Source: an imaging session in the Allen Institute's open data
# Inhibition that answers a flash late: visual cortex in a mouse that ran instead of working

When one picture replaced another, about a third of the inhibitory neurons recorded in this mouse's primary visual cortex gave an extra response within about a tenth of a second. Twenty-one of 441 cells instead answered the new picture much as they had the old one. Their response grew only when it appeared again, crested around its third showing, and took some six seconds to settle. Though scattered through the tissue, these cells rose and fell together, almost independently of the inhibitory neurons around them.

None of this served a visible decision. The mouse could have earned water by licking when the picture changed, and it answered none of 352 chances. It ran about 800 metres instead. The session therefore shows what cortical inhibition does in an active animal that is not reporting what it sees.

## The circuit and the experiment

Other work divides cortical inhibitory neurons into a few families. Parvalbumin (PV) cells deliver fast inhibition near the cell bodies of excitatory neurons. Somatostatin (SST) cells mainly inhibit dendrites. Cells containing vasoactive intestinal peptide (VIP) inhibit SST cells and are inhibited by them, and the two prefer weak and strong visual contrast respectively (Millman and colleagues, 2020). The outermost layer holds further types.

In this five-month-old female, the calcium indicator jGCaMP8s was expressed across inhibitory families, so every family name attached to a cell below is a guess. The cells lay in a column 400 µm wide, at eight depths from 36 to 324 µm, roughly layer 1 to the bottom of layer 2/3. Their activity is given as percent change in fluorescence (ΔF/F), and most plots show it relative to the cells' usual or pre-flash level. The neuropil, the mesh of labelled fibres around each cell, gives a second signal that can contaminate the first.

For an hour, one of eight photographs flashed for 250 ms every 750 ms. It typically repeated 12 times before another replaced it, and 191 flashes were skipped. Five minutes of grey screen came before and after, and a short film ended the session. In the standard protocol this is a return visit to a second, recently introduced image set.

The mouse received five free drops in the first minute, and only 13 licks were registered all hour, so few that a faulty lick sensor cannot be wholly excluded. It ran at a median 21 cm/s and stood still just 3% of the time. The flashes did reach its behaviour: speed swung by 2 cm/s in time with them, and the usual speed-up failed to come when a flash was skipped.

## A few cells answer a change one flash late

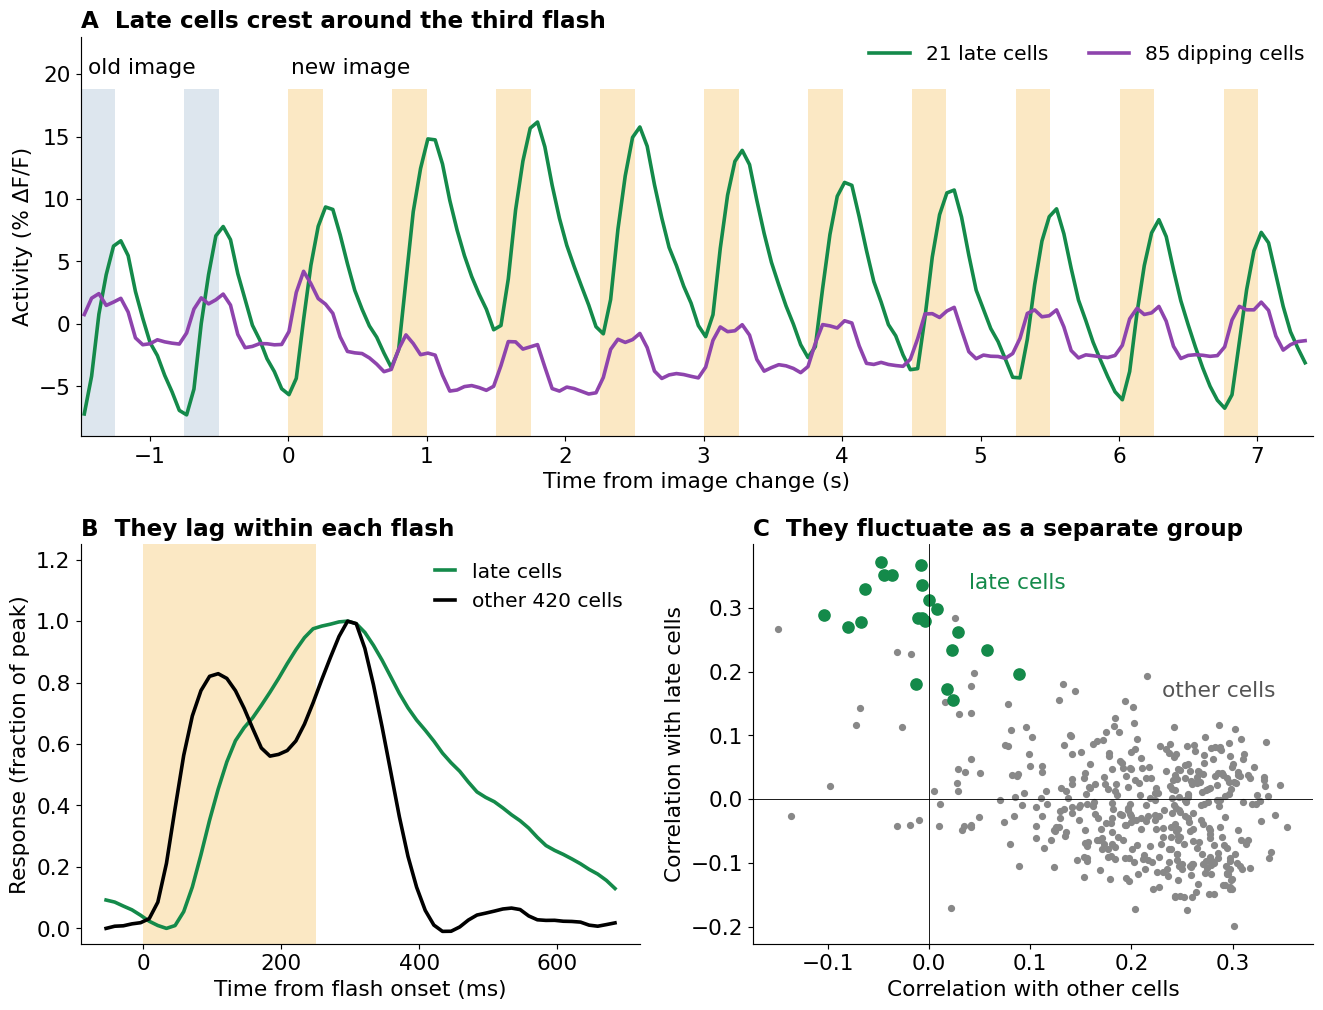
The 21 late cells were hardly more active on the first flash of a new image than on the last flash of the old one, by 1.5 percentage points. The excess reached 6.6 points on the second flash and 7.8 on the third, and was nearly gone by the ninth (panel A; shaded bars mark flashes). Every one of them peaked on the second, third or fourth flash. Cells picked out on half of the changes all repeated the pattern on the other half. The crest lost more than half its height in the last 20 minutes.

Lingering calcium adds to the crest but does not create it. The fresh rise evoked by each flash also grew, from 11.0% on the first to 13.7% on the second. On the 22 occasions when the second flash was skipped, the cells simply sank during the gap. The crest appeared whether the mouse sped up or slowed down, and the surrounding neuropil did not show it.

These cells were late within each flash too. They reached half their peak at about 115 ms, against 54 ms for the rest (panel B). They also cared more about which picture was shown. Image identity explained a median 24% of their flash-to-flash variation, against 8% in other cells. The most selective neuron of the session, at 198 µm, was a borderline member of the group. It held at 138% ΔF/F during its favourite picture and 4% during its least favourite.

Another 85 cells did the reverse. They dipped by 3.9 points on the second flash and recovered over the next several. Their neuropil dipped too, but two-thirds of the effect remained without it. Sixty of them lay between 198 and 278 µm, a band holding only 38% of all cells.

SST cells are the best guess for the late group, though the support is indirect. In other work they respond later than their targets to small stimuli, but that delay disappears with large ones (El-Boustani and Sur, 2014). Stimuli made familiar over days also recruit SST cells while PV cells withdraw (Hayden and colleagues, 2021). Excitation that first strengthens with repetition and then adapts would produce the crest, and the late cells might in turn suppress the dipping cells. One result counts against so direct a link: a larger crest on a given change did not come with a deeper dip (correlation −0.04).

## The late cells fluctuate as a group of their own

Most inhibitory cells waxed and waned together, beyond what image, repetition and running speed explained. Ordinary pairs had a correlation of 0.21. The late cells stood outside this common fluctuation. They correlated at 0.28 with each other and at −0.01 with everyone else (panel C above). Strong responses alone do not produce such isolation, since the 21 most responsive other cells still followed the crowd, at 0.16.

Closeness did not bind them either. They occurred at all eight depths, and pairs more than 200 µm apart still correlated at 0.24. Nor did a shared taste in pictures: their image preferences correlated at about 0.14, no more than those of ordinary pairs. Their coupling was untouched by discounting the neuropil (0.27), and it was already present on the grey screen before any picture appeared (0.38). About a dozen further cells leaned clearly towards the group, so 21 is probably an undercount.

Cells that prefer largely different pictures yet fluctuate together probably share an input unrelated to picture content. Common inhibition from VIP cells, a neuromodulator or electrical coupling could each supply it. This session cannot choose among them.

## Each flash brings two waves, and a change boosts the first

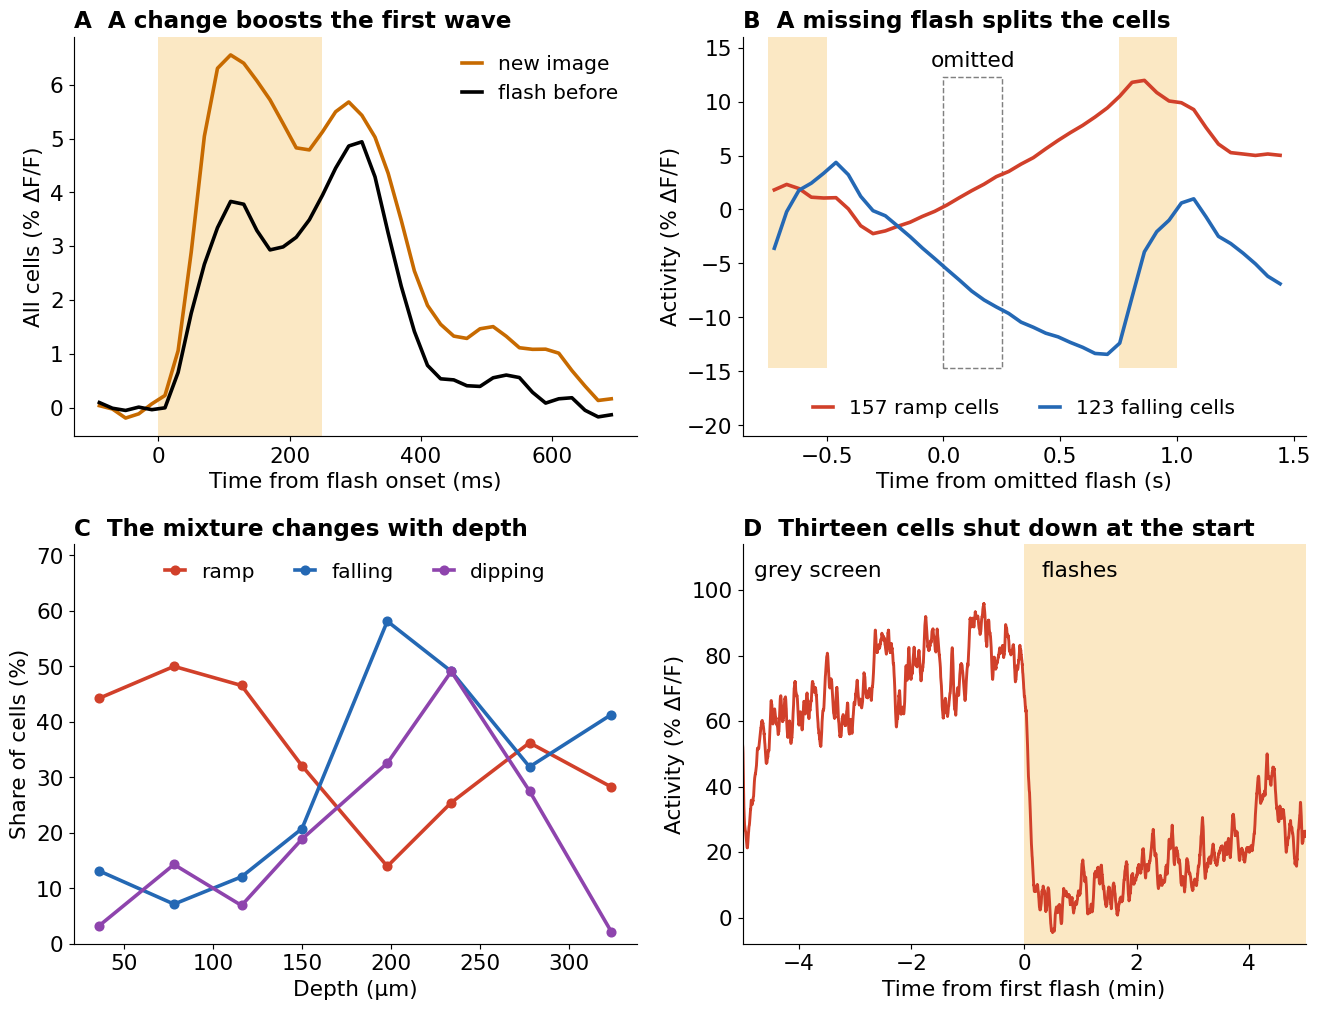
The population answered a repeated flash twice, with peaks near 115 and 305 ms. Nearly half of the individual cells (47%) showed both peaks. The neuropil carried the same two waves, and subtracting it completely left a fainter double shape about a third the size. The second wave began near 200 ms, while the picture was still on, so it cannot be purely a response to the picture vanishing.

A new image raised the first wave 1.8-fold, from 3.5% to 6.3% (panel A). It raised the second only 1.2-fold, an increase too small to be sure of. The early boost was reliable in 158 cells, and only three showed the opposite. It lasted exactly one flash.

Fresh, unadapted excitatory input is the simplest explanation. The same old image evoked almost as large a first wave (5.8%) when it returned after a skipped flash. The match is only partial, because that pause also raised the second wave 1.5-fold and favoured largely different cells. The second wave may come from the cortex's own feedback. The two peaks are spaced like the 5 Hz oscillation that familiar stimuli evoke in this area (Gao and colleagues, 2021), but two peaks are too few to establish a rhythm.

## A third of the cells climb when the screen stays grey

A skipped flash split the population (panel B above). In 157 ramp cells (36%), activity climbed by an average of 9.6 points. In 123 falling cells (28%), which included 19 of the 21 late cells, it sank by 10 points. Ramp cells made up 47% of the cells down to 116 µm and 27% of those from 198 µm down. Falling cells showed the opposite gradient, 11% against 44% (panel C). The deeper four depths gave much brighter signals, but both gradients held with or without subtracting the neuropil.

The climb began about 300 ms before the missing flash was due and passed through that moment without a step. It looks more like release from the previous picture than detection of an error. Electrical recordings in this task show the same uninterrupted ramp (Nitzan and Buzsáki, 2025), and identified VIP cells are known to produce such ramps (Garrett and colleagues, 2020). Here the ramp appeared with no earned reward and almost no registered licking.

Thirteen cells were extremely active on the opening grey screen. All were ramp cells, and all lay within 150 µm of the surface. They stood at 80% ΔF/F at the end of that period, then fell to 8% within about ten seconds of the first flash, just as the first free water arrived. Five minutes later they had crept back to about 30% (panel D). They could be contrast-suppressed VIP cells or layer 1 cells. Oddly, the grey screen after the task did not revive them: they stayed at 18%, against 17% just before. Their early activity may have depended on the state of a mouse waiting for the session to begin, although they also dimmed over the hour, possibly by drifting out of focus.

## The common response fades while differences between pictures persist

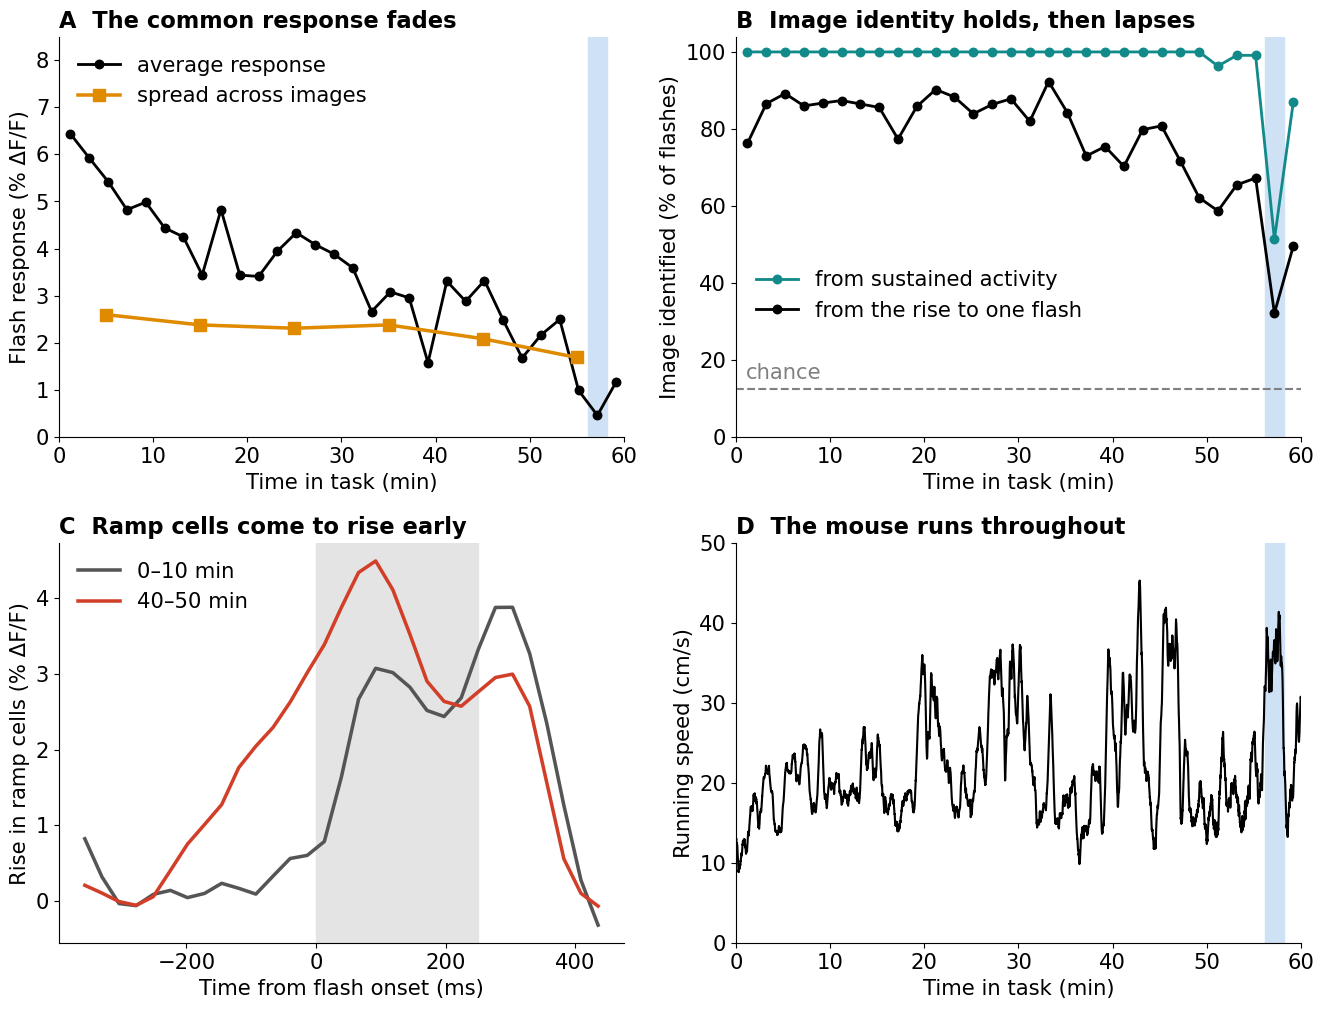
The average rise evoked by a repeated flash fell from 5.8% in the first ten minutes to 2.6% in minutes 40 to 50 (panel A). It shrank in 86% of cells and at every depth. The fall was as large at matched running speeds. The focus drifted by roughly 10 µm, but average brightness held steady, and the 100 cells whose own brightness barely changed still lost 46% of their response.

On average, cells lost nearly as much for their worst picture as for their best. Responses to the best image fell from 8.3% to 4.7%, and to the worst from 3.6% to 0.3%. The spread of responses across images therefore shrank by only a fifth, from 2.6 to 2.1 points. The rise evoked by a single flash identified the picture 86% of the time early on and 77% of the time in minutes 40 to 50, where chance is 12.5% (panel B).

The cells' sustained activity, which builds up over several repeats, did better still. From a picture's fourth showing onward, it identified virtually every flash for 50 minutes. The pattern did shift, which could reflect plasticity, gaze or focus, but it stayed recognisable. The early pattern of single-flash rises identified only 49% of flashes in minutes 40 to 50, whereas the early sustained pattern still identified 89%.

Meanwhile the ramp cells changed their timing (panel C). At first they waited for the flash, rising only 0.6 points in the quarter second before it. By minutes 40 to 50 they rose 3.0 points ahead of it. Their climb during skipped flashes also grew, from 7.4 points in the first 20 minutes to 11.7 in the next 30.

Garrett and colleagues found VIP cells driven by novel images but ramping between familiar ones, and left open whether that switch needs reward. This session shows a partial shift in the same direction within one hour, with no reward after the first minute. The shift was not special to ramp cells, however, and need not be learned anticipation. Other cells' traces tilted upward by as much, both between flashes and during skipped ones. Habituation of a drive common to all pictures may simply have uncovered a ramp that was always there.

## For two minutes near the end, the pictures almost stop getting through

In the last ten minutes the fade deepened. The picture-specific signal shrank further, and identification from a single flash's rise dropped to 52%. Sustained activity still identified 96% of flashes, apart from one lapse. In those worst two minutes (blue band in the figure above), the average flash response was only 0.4%. Identification fell to 32% from the rise and 51% from sustained activity. The falling cells sank most of the way to their grey-screen level while the ramp cells stayed high. The circuit behaved almost as if the screen were blank.

The mouse was running at 36 cm/s (panel D), so it was not asleep. Speed does not explain the lapse either, because equally fast running earlier left identification from the rise at 80%. The cells remained healthy: minutes later, 92% of them followed the film reliably across its repeats. A partly closed or obscured eye is the most economical guess, and a central gating of visual input is another. No eye measurements were available to decide. A milder form of the same thing could have contributed to the earlier fade, though picture differences then weakened much less than the common response.

## Running faster pushes cells in both directions

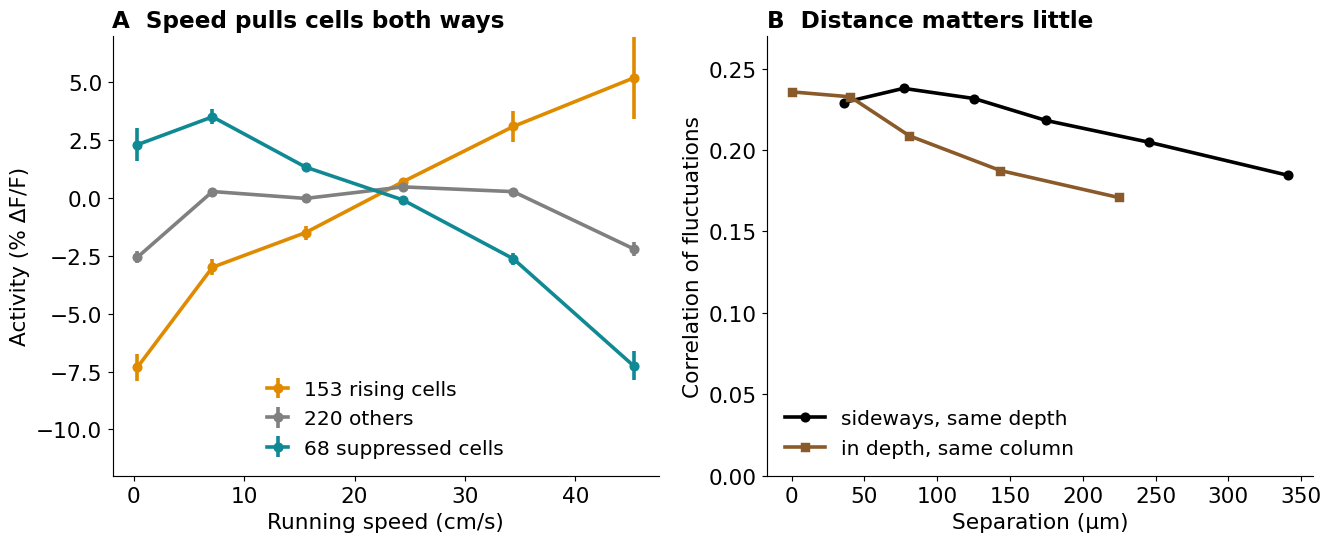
Brief halts lowered activity in 80% of cells, compared with running at 10 to 20 cm/s. That agrees with the known activation of all three main families by locomotion during visual stimulation (Pakan and colleagues, 2016). Across the full range of speeds, though, the cells parted ways (panel A). With slow drifts set aside, activity rose with speed in 153 cells (35%) and fell in 68 (15%). Cells largely kept their preference from the first half of the task to the second (correlation 0.77).

For the typical cell, speed explained only about 1% of the variation in activity. A few cells were far more sensitive. The most suppressed, at 234 µm, correlated with speed at −0.46 during the pictures and −0.68 on the final grey screen.

Both the rise and the suppression followed speed within a fraction of a second and survived complete subtraction of the neuropil, so they probably belong to the cells themselves. Small movements of the brain during running could still contribute. One guess is that the rising cells inhibit the suppressed ones. Against a simple reading of ramp cells as running-driven VIP cells, they were no more likely to rise with speed than falling cells were (36% against 33%).

## Depth separates cells somewhat more than sideways distance does

Cells within 50 µm of each other at one depth shared fluctuations with a correlation of 0.23. Cells more than 300 µm apart still reached about 0.18 (panel B above). A vertical separation of about 225 µm brought the figure down to 0.17. Picture preferences in sustained activity showed the contrast more sharply. Their similarity slipped from 0.19 to 0.15 across the width of the field, but halved, to 0.09, over that vertical distance. Preferences in the quick rise to each flash diverged about as steeply sideways as in depth. Their similarity fell from 0.26 to 0.13 across the field, perhaps because distant cells view different parts of the picture.

Much of the shared fluctuation was also present in the neuropil. Discounting it left correlations near 0.05, with the depth gradient intact and almost no sideways gradient. This is a harsh correction, because inhibitory fibres carry real shared activity too. The likely arrangement is that inhibitory cells share much of their slower input widely across the cortical sheet, while their inputs and family mixture change with depth. In this one mouse, knowing that two cells were both late cells said more about their moving together than knowing they were neighbours.

